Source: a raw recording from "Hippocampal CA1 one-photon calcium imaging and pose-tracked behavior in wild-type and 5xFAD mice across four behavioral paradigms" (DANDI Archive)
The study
The authors imaged dorsal hippocampal CA1 of freely moving mice with a head-mounted one-photon miniscope through a GRIN lens, in three open-field paradigms and a contextual fear task. In the plain open field and the fear task, wild-type and 5xFAD (amyloid model of Alzheimer's disease) mice received saline or the NMDA-receptor blocker MK-801.

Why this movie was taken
It is one of 201 sessions collected to ask how CA1 cells represent place, movement, objects and context across days, genotypes and treatments; the excerpt was not chosen for its content. A 12-month-old male 5xFAD mouse explores a round 98 cm arena on day 2 of 3, about 7 min after MK-801 (0.3 mg/kg i.p.). GCaMP6s brightens as calcium rises. Left: fluorescence at fixed contrast. Right: local dF/F above each pixel's 30th percentile, diffuse background removed, black 0 to white +129.7%; field-wide changes show only on the left. The clip lasts 59.43 s (178 frames, about 0.34 s apart, each averaging 10), starting 282 s into the session; 2.12 µm per pixel. The video was motion-corrected and lossily compressed. Scored behaviour: speed about 1 cm/s until 22 s, then 1–12 cm/s; rearing 20.8–23.3 s; by the wall except 31.8–32.8 s.

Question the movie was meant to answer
Which CA1 cells are active, when, and does their activity relate to the mouse's behaviour?

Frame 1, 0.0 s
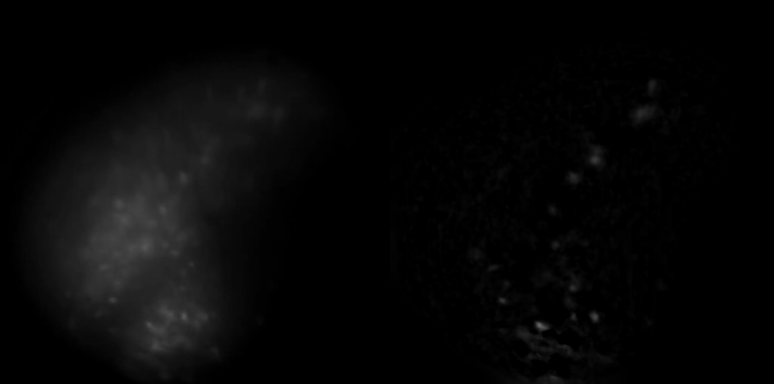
The CA1 cells under this lens are probably mostly pyramidal neurons, packed in a thin layer, although the CAG promoter is not specific to them. Excitation from CA3 and entorhinal cortex drives them, and local interneurons hold them in check, so normally few fire at once, many of them place cells tuned to the animal's location. A burst of spikes opens voltage-gated calcium channels, and GCaMP6s reports the calcium rise with a decay of a second or more, so each bright soma reflects recent firing rather than single spikes. NMDA receptors add dendritic calcium and support plasticity. MK-801 blocks their open channels. Its net effect on CA1 is uncertain: weaker interneuron drive could disinhibit pyramidal cells, but in miniscope work at 0.2 mg/kg CA1 calcium signals fell while cells became more correlated [PMC11592077]. In a 12-month-old 5xFAD mouse, amyloid pathology is expected to disturb the network too, but one animal cannot separate the two effects.

At this moment the network is sparsely active: roughly a dozen soma-sized spots stand above their own baseline, scattered through the field and densest near its lower edge, while many cells visible in raw fluorescence stay near baseline. The mouse is almost still by the wall, so this is a low-movement state. Broad raw glow mixes out-of-focus cells and neuropil; thin streaks among the lower cells may be processes or residual tissue motion, so I would not count them as firing.

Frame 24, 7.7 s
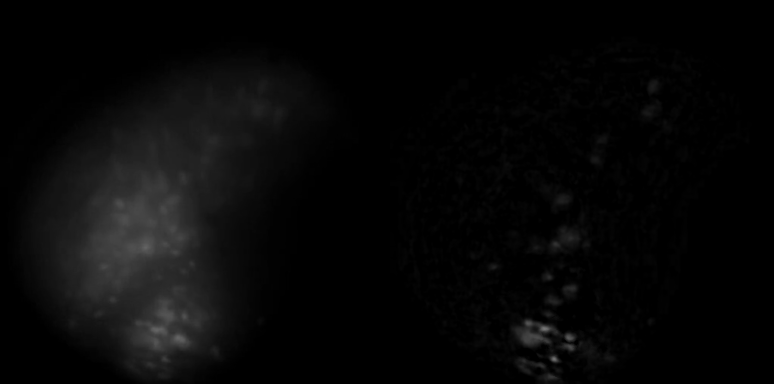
The active set of CA1 cells turns over while the mouse stays nearly still by the wall, so changing place input is an unlikely driver. Cells in the upper part of the field that were above baseline at the start fade over about 4 s. That is slower than one GCaMP6s decay, so their firing probably tapered off rather than stopping at once. From about 4 s several mid-field cells rise and stay up for seconds, which suggests repeated bursts, while one near the lower edge rises at 4 s and is nearly gone by 6.4 s.

The lower cluster strengthens most, from 2.7 s and again by 7.7 s, when raw fluorescence there also rises. Its diffuse patch could be out-of-focus cells or neuropil, and its streaked pattern leaves room for local tissue shift. In other work, immobile CA1 reactivates cells during sharp-wave ripples, but these frames are too slow to show them. Weakened inhibition under MK-801 could prolong firing, though nothing here tests it.

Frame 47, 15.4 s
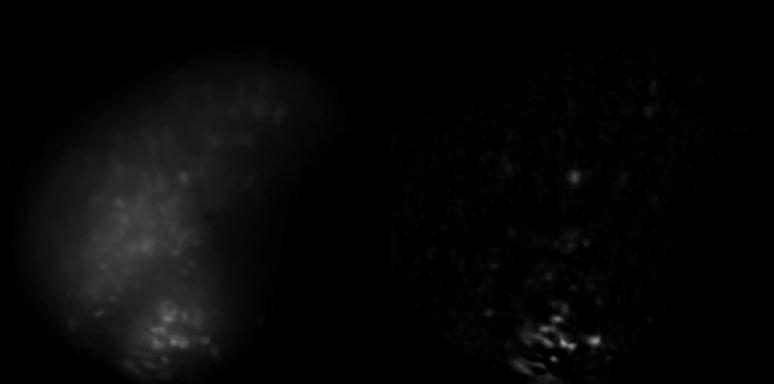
CA1 keeps handing activity from cell to cell while the mouse remains nearly still by the wall, so these bursts are not tied to running. The mid-field cells that were sustained at 7.7 s mostly sink toward baseline by about 11 s, and the diffuse patch in the lower cluster weakens as well. Meanwhile the lower-edge cell that fired at 4 s fires again by about 8.1 s, peaks near 10.1 s and is largely gone by 14.1 s, so it is recruited repeatedly without any change of place. Its immediate neighbour rises weakly at 10.1 s, then strongly from about 13.1 s, up to a second before an isolated cell higher up lights at about 14 s.

These compact spots also brighten in raw fluorescence, and the isolated cell jumps within a few tenths of a second and then fades with a time constant of about 3–4 s. That fits a brief spike burst followed by GCaMP6s decay, perhaps with a little later firing. Separate timing in adjacent cells suggests individual drive rather than one shared local calcium wave; their order could be chance. The streaked lower cluster stays active but reshapes, probably through overlapping cells, since the tissue moves sideways by less than about 1 µm.

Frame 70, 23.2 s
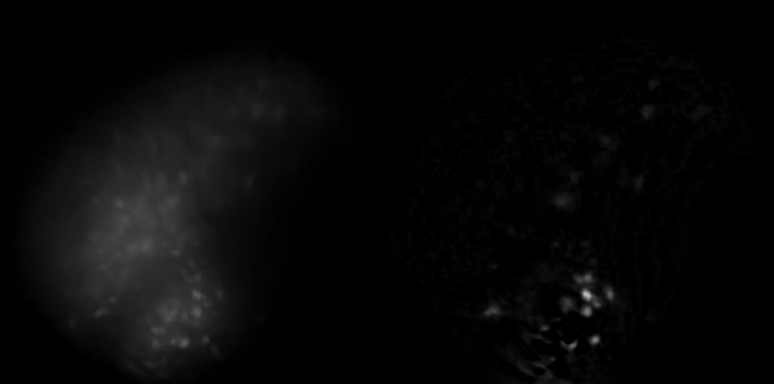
CA1 switches from staggered, cell-by-cell firing to a nearly simultaneous activation as the mouse finishes rearing and starts to move. Until about 21.8 s cells fire one or a few at a time: the isolated cell fades over several seconds, small cells beside the lower cluster light near 16 s, one of which keeps strengthening, the lower-edge cell fires a third time near 18 s, and a cell in the upper field comes on abruptly near 20.8 s as the rear begins. The neighbour that lit at about 13 s stays up throughout, far longer than one GCaMP6s decay, so it probably keeps firing.

Then, from about 22.5 s and within roughly a second, several adjacent cells beside the cluster brighten together, along with one farther to the side. They are also compact and brighter in raw fluorescence, which favours spiking. The tissue shifts sideways by less than about 1 µm across the rear, so lateral motion is a poor explanation, although a small focus change cannot be excluded and could add to the dimming of the streaked cluster. Shared input at the behavioural transition is a plausible cause, with weaker inhibition perhaps letting more cells respond. One coincidence cannot establish tuning to rearing, movement or place.

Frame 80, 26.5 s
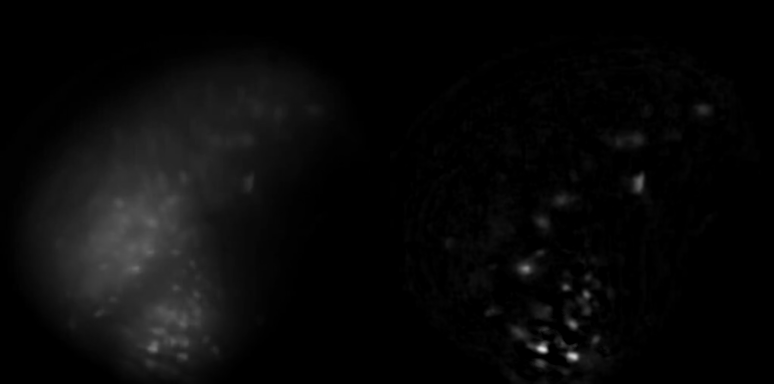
CA1 replaces the group that fired around the rear with a new, more scattered set as the mouse moves along the wall. Most cells beside the lower cluster dim over about 3 s while holding their positions, as expected for GCaMP6s decaying after a common burst; one of them fires again near 24.8 s.

The new cells first join in steps: an upper cell by 23.8 s, a mid-field cell by 24.5 s, then a cell at the far upper end by 25.5 s. Between about 25.2 and 25.9 s recruitment becomes nearly synchronous. At least half a dozen cells spread from the upper field to the lower edge jump together, among them the isolated upper cell that had fired during the rear and a bright mid-field cell, and by 26.5 s two cells at the lower edge are brightest, also in raw fluorescence. Cells this far apart rising together point to shared input, perhaps related to walking, which is near its fastest so far. The earlier steps would suit place cells taking over in turn, but one pass cannot show tuning.

The raw glow rises across the whole field in the same second, probably neuropil and out-of-focus cells receiving more input plus their scattered light, although blood-flow changes could contribute.

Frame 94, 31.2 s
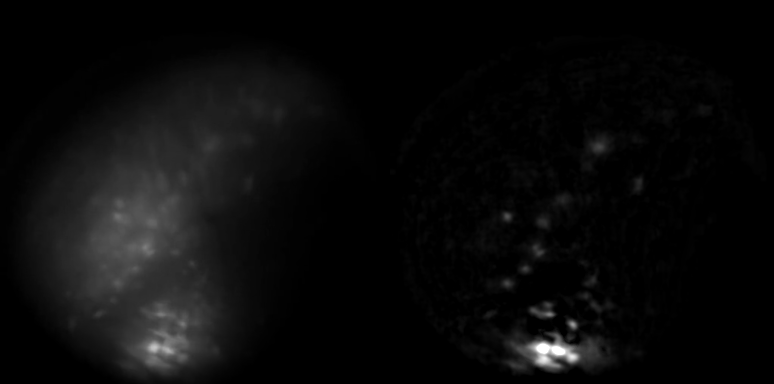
Activity in CA1 concentrates in a small group of cells at the lower edge while recruitment elsewhere continues one cell at a time. A cell there that was already active, and a neighbour that emerges around 29.5–30 s, climb steeply together by 31.2 s, until both reach the display ceiling. Raw fluorescence rises at the same spots, which favours intense spiking. The surrounding halo is probably scattered light plus calcium in nearby neuropil and out-of-focus cells. Shared excitatory input could drive the pair, and weakened inhibition could amplify it, but neither is tested. The tissue moves sideways by less than about 1 µm, so tissue shift adds little to the rise.

Farther up, a mid-field cell fades as one neighbour joins by 28.2 s and another by 29.5 s. An upper cell also appears then and strengthens, while the earlier isolated cell declines over about 4 s. This staggering still suits place-related firing along the wall. The lower burst comes just before the mouse leaves the wall, but one coincidence cannot link them.

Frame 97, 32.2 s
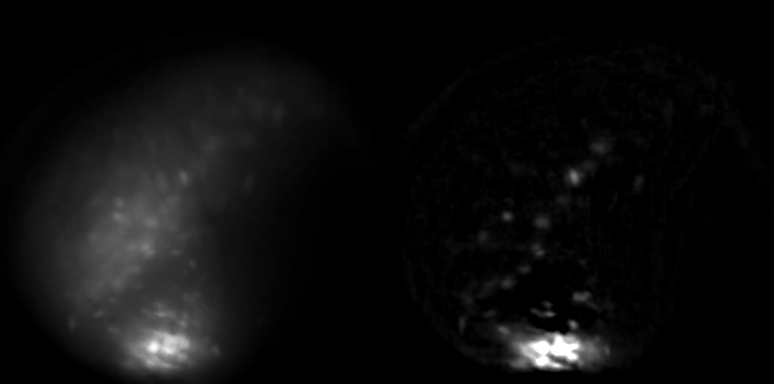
The lower burst grows from a pair of CA1 cells into a regional rise in calcium. The two cells hold their places at the display ceiling while tissue between and beside them joins within about 1 s, and raw fluorescence rises over the same patch. The tissue moves sideways by less than about 1 µm, so motion is a poor explanation. Recruited neighbours, active neuropil and scattered light probably all contribute. Shared or recurrent excitation with weakened inhibition could produce this; 5xFAD hyperexcitability is another candidate, and no clear travelling front is seen. The rise began before the mouse left the wall at 31.8 s, so that departure did not trigger it.

Elsewhere turnover continues: a cell in the upper mid-field appears by 31.6 s and is compact and bright in raw fluorescence by 31.9 s, which favours a spike burst near the departure. Its upper neighbour fades, as do several mid-field cells, although background subtraction may exaggerate dimming close to the burst.

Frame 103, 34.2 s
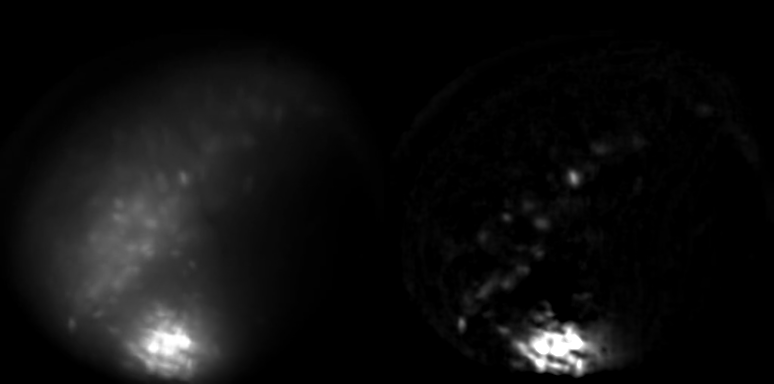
The lower CA1 group holds its high-calcium state and extends inward from the lens edge. Its core stays at the display ceiling for the full 2 s, so its peak is hidden, but raw fluorescence keeps rising, which favours continued calcium entry over decay from one earlier burst. From about 33.6 s the formerly dark tissue just above it begins to fill in. This could be recruitment of adjoining cells and neuropil, or the start of a slow calcium spread. Cells around it keep their positions to within about 1 µm, so tissue shift does not explain the advance. The rise continues after the mouse returns to the wall at 32.8 s, so it is not confined to the brief off-wall visit.

Elsewhere, the upper mid-field cell stays bright, probably with repeated spiking, while its upper neighbour fades. A compact cell to the side of the burst strengthens steadily, and an elongated band nearby also brightens, perhaps overlapping cells or processes.

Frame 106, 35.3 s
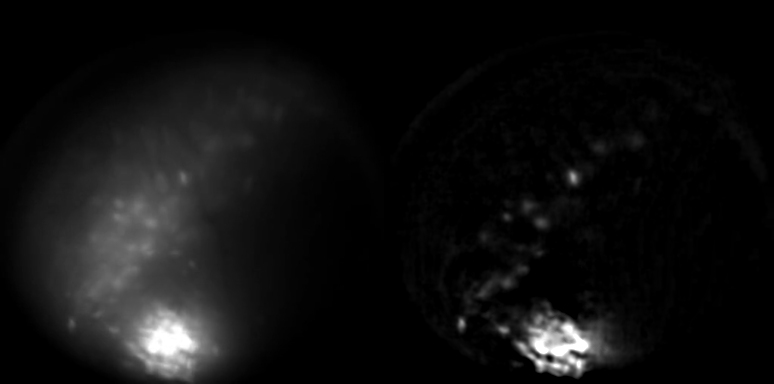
The calcium rise in lower CA1 now spreads inward rather than only intensifying. The faint, loop-like patches above the core fill in progressively until they join it by 35.3 s, and raw fluorescence there expands too. Reference cells to the side and in the upper mid-field hold their positions, so tissue shift does not explain this advance. The edge moves very roughly 10–20 µm in 1 s. That is far slower than normal axonal conduction, and slower too than spreading depolarization in hippocampal slices, about 2.6–8.6 mm/min or 40–140 µm/s [PMC8663723]. It does match the 5–25 µm/s of calcium microwaves, an abnormal travelling rise reported in CA1 after viral expression of calcium indicators [PMC11265795]. That report used the synapsin promoter and this mouse carries a CAG construct, so the match is suggestive only. Stepwise recruitment of hyperexcitable cells remains possible.

The core's centre turns grey in dF/F while its raw signal stays at the ceiling, so clipping and background subtraction probably explain this better than recovery.

Farther away, the upper mid-field cell and its scattered companions change little, so the surge is still local.

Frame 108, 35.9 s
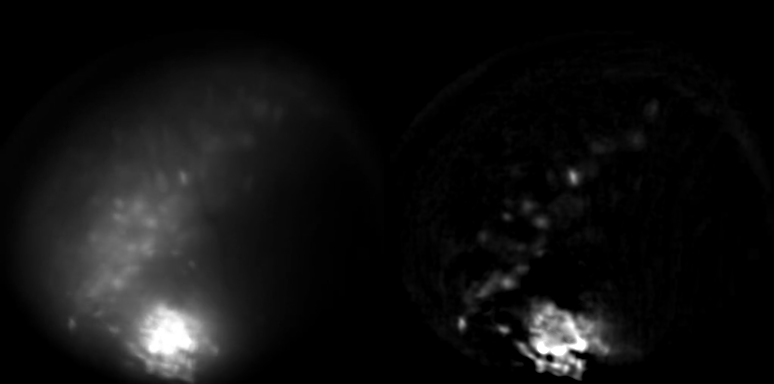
The calcium surge in lower CA1 now advances on two sides at once. Inward, the loops fill into a nearly continuous bright sheet whose edge moves on by roughly 15–20 µm in about 0.7 s, slightly faster than before. On the side facing the darker half of the field, a diffuse glow sharpens by 35.6 s into patches that brighten further by 35.9 s. Reference cells keep their positions and raw fluorescence expands too, so this is unlikely to be tissue shift. Scattered light could supply the glow but not easily the new fine structure, so neighbouring cells and neuropil are probably being recruited. Contiguous, uneven growth suits either local recurrent recruitment or a slow spreading calcium wave, and does not separate them. Behind the advance, the margin at the lens edge, where the raw signal was never clipped, has begun to dim by about a tenth of its rise.

The elongated band and its adjoining cell strengthen modestly, and a compact cell at the far upper end appears by 35.6 s. The other distant cells stay much as they were, so ordinary scattered activity continues outside the surge.

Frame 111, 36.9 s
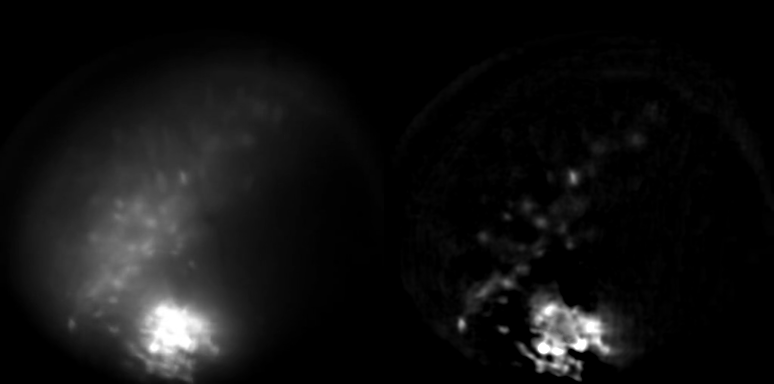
The surge in lower CA1 now behaves like a moving band: it intensifies along its newly recruited flank and still creeps inward while its oldest part starts to empty. The patches that emerged on the flank by 35.9 s brighten step by step, and the strongest nears the display ceiling by 36.9 s. Raw fluorescence rises over the same tissue, so cells and neuropil there are probably loading with calcium, not just catching scattered light. The inward edge moves on by roughly another 15 µm. As on the inward side, faint signal comes first and strong calcium entry follows, which could reflect subthreshold recruitment followed by bursting, or a slow wave advancing unevenly.

At the lens-edge margin, where raw fluorescence never reaches its ceiling, the rise has already fallen to about two-thirds of its peak, and one of the two founding cells dims in raw fluorescence too. Recovery of the first-recruited tissue is therefore real, although the centre of the surge is still clipped and cannot be read.

A soma-sized spot near the inward edge brightens by 36.3 s and stays up, so cells inside the surge are not all in step. Outside it, a small mid-field cell emerges and the far upper cell fades, so sparse turnover continues without field-wide recruitment.

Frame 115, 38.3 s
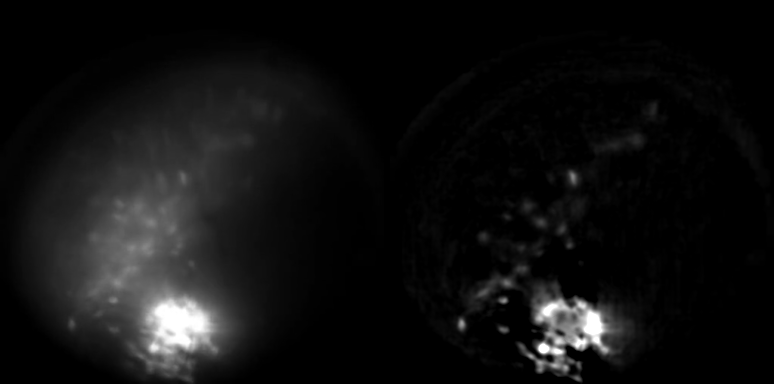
The surge in lower CA1 shifts its strongest calcium entry to its leading flank and closes the gap between its two recruited sides. The flank patch reaches the display ceiling by 37.3 s, then extends inward along the same side. In the notch between the flank and the older inward edge, a faint spot appears at 37.3 s and becomes bright tissue joined to both by 38.3 s. Nearby cells hold their places, so this looks like recruitment of adjoining cells and neuropil. The smooth glow beyond the flank could still be scattered light. The inward edge itself slows, gaining less than about 10 µm.

The oldest part keeps emptying: at the lens-edge margin, unclipped in raw fluorescence, the rise is down to about half its peak by 38.3 s. Summed over the surge, raw fluorescence crests at about 37.3 s and begins to fall while the flank is still filling. That is a wave with a recovering or silenced wake. Only the grey centre stays ambiguous, because there the raw signal is clipped for most of the interval and background subtraction can hollow out a broad plateau.

Farther away, an elongated patch and a cell at the upper end strengthen while several mid-field cells and the elongated band fade, so turnover continues outside the surge.

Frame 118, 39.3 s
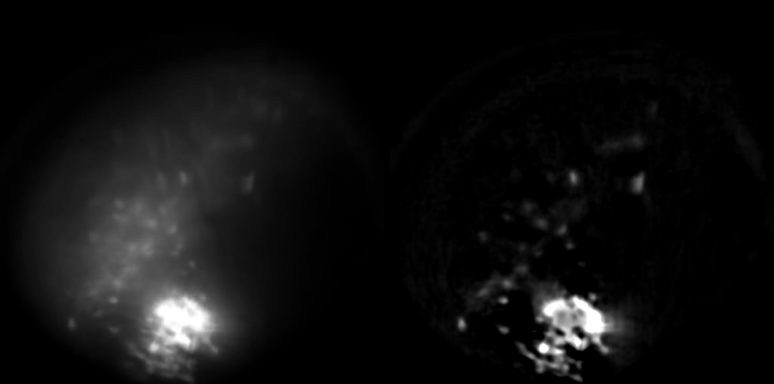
The surge in lower CA1 now brightens only at its front, while the whole is already waning. The joined flank and inward edge form an almost continuous high-calcium arc around the greyer core. The bridge filled by 38.3 s thickens and reaches the display ceiling by 38.9 s, yet the outer boundary advances by less than about 10 µm and stops at about 39 s, much slower than the inward spread near 35 s. Just ahead of the arc, a small spot emerges at 38.9 s and strengthens by 39.3 s, probably the next cell or process to be recruited.

Gaps on the trailing side deepen, and the unclipped raw rise at the lens-edge margin is down to little more than a third of its peak. Summed over the surge, raw fluorescence has lost roughly a fifth of its 37.3 s maximum. An active front with an emptying wake describes this well, though clipping hides part of the core until almost the end of the interval. Sequential recruitment of neighbouring cells, each active for a few seconds, would look the same.

Well away from the surge, an isolated cell switches on within about 0.3 s, compact in raw fluorescence too, suggesting a separate spike burst. The far upper cell and elongated patch dim, so sparse turnover persists.

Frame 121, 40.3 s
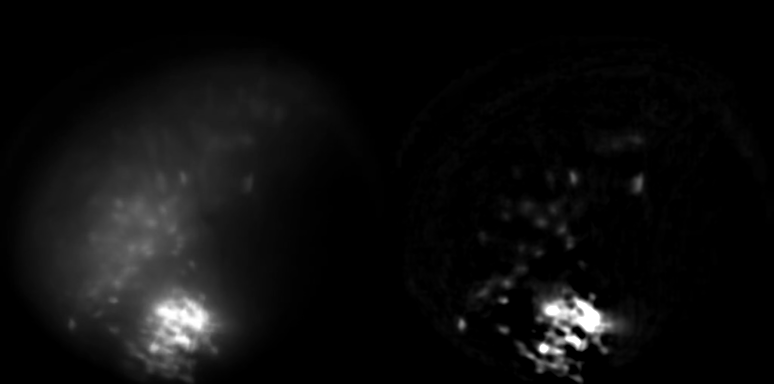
The surge in lower CA1 has stopped growing, and its decline now reaches the front as well. The continuous arc breaks into separate bright patches within about 1 s, and the core's raw signal, clipped until about 39 s, drops far enough to reveal gaps through it. The fall that began at the lens edge near 35 s has therefore crossed the core. The gaps may also mark cells or vessels that never filled.

The leading flank stays at the dF/F ceiling, but its raw signal dips too, while the older core and trailing side are already much dimmer, so tissue recruited later mostly empties later. Calcium entry has probably fallen below clearance in many cells as firing wanes, through inhibition, potassium currents or depolarization block. A confined patch, a slow front and activity lasting only seconds at each place resemble the calcium microwaves seen after viral indicator expression [PMC11265795]. A focal seizure-like burst remains possible; the calcium signal alone cannot decide.

The spot just ahead of the arc persists without extending the front. The isolated distant cell fades gradually, as expected after a brief burst, and the mid-field glow falls, perhaps partly from less scattered light.

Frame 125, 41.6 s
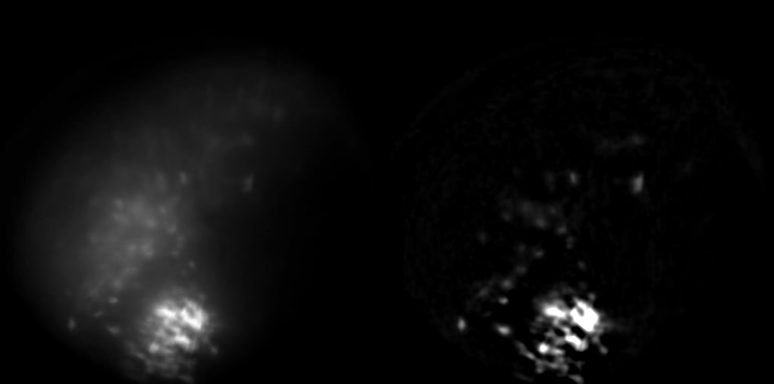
The surge in lower CA1 keeps subsiding, with cells and neuropil losing calcium where they stand and no front moving onward. Raw fluorescence falls steadily over 1.3 s while the main bright patches and gaps keep their positions. The most recently recruited flank still reaches the display ceiling, but a roughly cell-sized gap opens more clearly inside it, perhaps an early-emptying or never-filled cell, or a vessel. The smooth glow beyond the flank fades in parallel, supporting scattered light as its source.

The decay is gradual, probably because pumps and exchangers are clearing a large calcium load, GCaMP6s lags behind, and some cells may still be firing at a lower rate. Which process ended the burst cannot be read from calcium alone.

Outside it, one cell beside the surge strengthens modestly, while several mid-field spots blur into a faint patch; slight defocus could contribute. Activity beyond the surge therefore continues without visible wider suppression.

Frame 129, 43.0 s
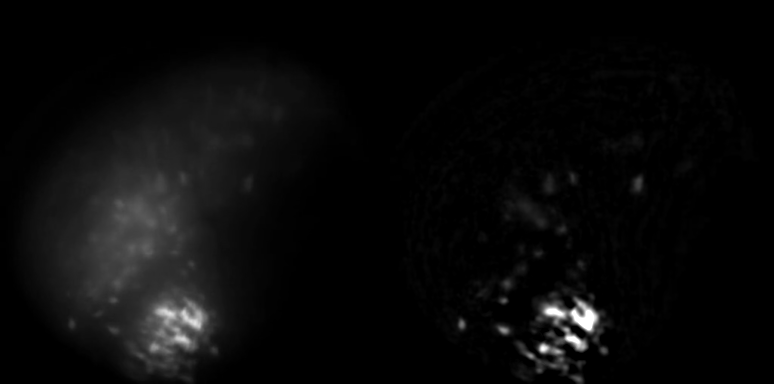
CA1 tissue in the surge keeps unloading calcium, with no renewed burst and no recruitment beyond its edge. Over 1.4 s the same patches and gaps stay in place while raw fluorescence falls across them. The late-recruited flank remains brightest and still reaches the dF/F ceiling, and the older trailing side is dimmer, so the order of emptying suggested at 40.3 s persists.

The flank has been falling for about 4 s and the trailing side for about 8 s, yet much of the tissue is still above baseline. The decay is nearly exponential, with a time constant of about 4 s, at the slow end of what single cells in this clip show after ordinary bursts, about 1.5–4.5 s. GCaMP6s decay from a large calcium load could therefore account for most of the tail, with little residual firing needed.

Elsewhere, the bright upper mid-field cell and several smaller mid-field spots dim gradually, and the diffuse glow between them also weakens. Falling local activity would explain this, though less scattered light or slight defocus could contribute. Some distant cells stay active, so there is no clear field-wide silencing after the surge.

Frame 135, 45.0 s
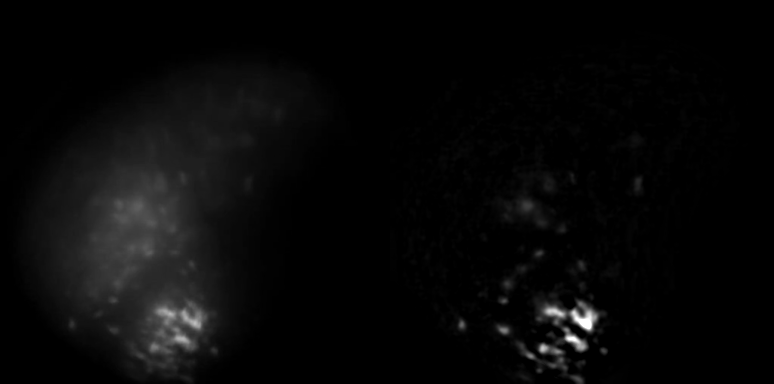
CA1 tissue in the lower surge keeps clearing calcium where it stands, while ordinary one-cell recruitment restarts in the mid-field. The late-recruited flank still reaches the dF/F ceiling, but its saturated area shrinks smoothly over 2 s. The older patches turn grey in the same positions, with raw fluorescence falling too. No patch re-brightens and no neighbour joins, so the decline looks like slow unloading, perhaps with waning residual firing, rather than repeated discharges. This long tail does not separate a seizure-like burst from a slow calcium wave.

In the mid-field, a roughly soma-sized spot rises by 44.7 s within the faint diffuse patch, and raw fluorescence brightens slightly there. This is probably a new spike burst in a somewhat out-of-focus cell. A smaller cell between it and the surge strengthens modestly by about 44 s. The upper mid-field cell keeps fading over seconds, which suggests its firing is tapering off. Local network excitability therefore persists outside the surge.

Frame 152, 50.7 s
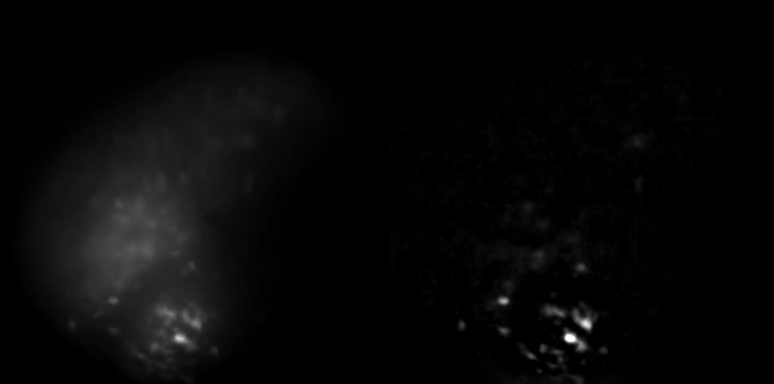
CA1 tissue in the surge keeps unloading calcium for nearly 5 s, then one cell within it fires afresh. Until about 49.7 s the patches fade in place and the ceiling area on the late-recruited flank shrinks, while the mid-field spot that rose near 44.7 s also decays gradually.

From 50.0 s a compact, soma-sized spot in the lower band of the surge jumps to the dF/F ceiling and stands out in raw fluorescence, although its neighbours keep dimming. That favours fresh spiking, so at least this cell has escaped any silencing. Cortical spreading depolarization usually suppresses firing for longer, so this counts modestly against it. It does not choose between a focal seizure-like burst and the calcium microwaves described after viral indicator expression [PMC11265795].

Within the same second, a cell to the side of the surge and another just above it brighten, and the broad mid-field glow rises. Shared excitatory input to cells and neuropil is probable, perhaps related to movement. The surge itself does not re-ignite.

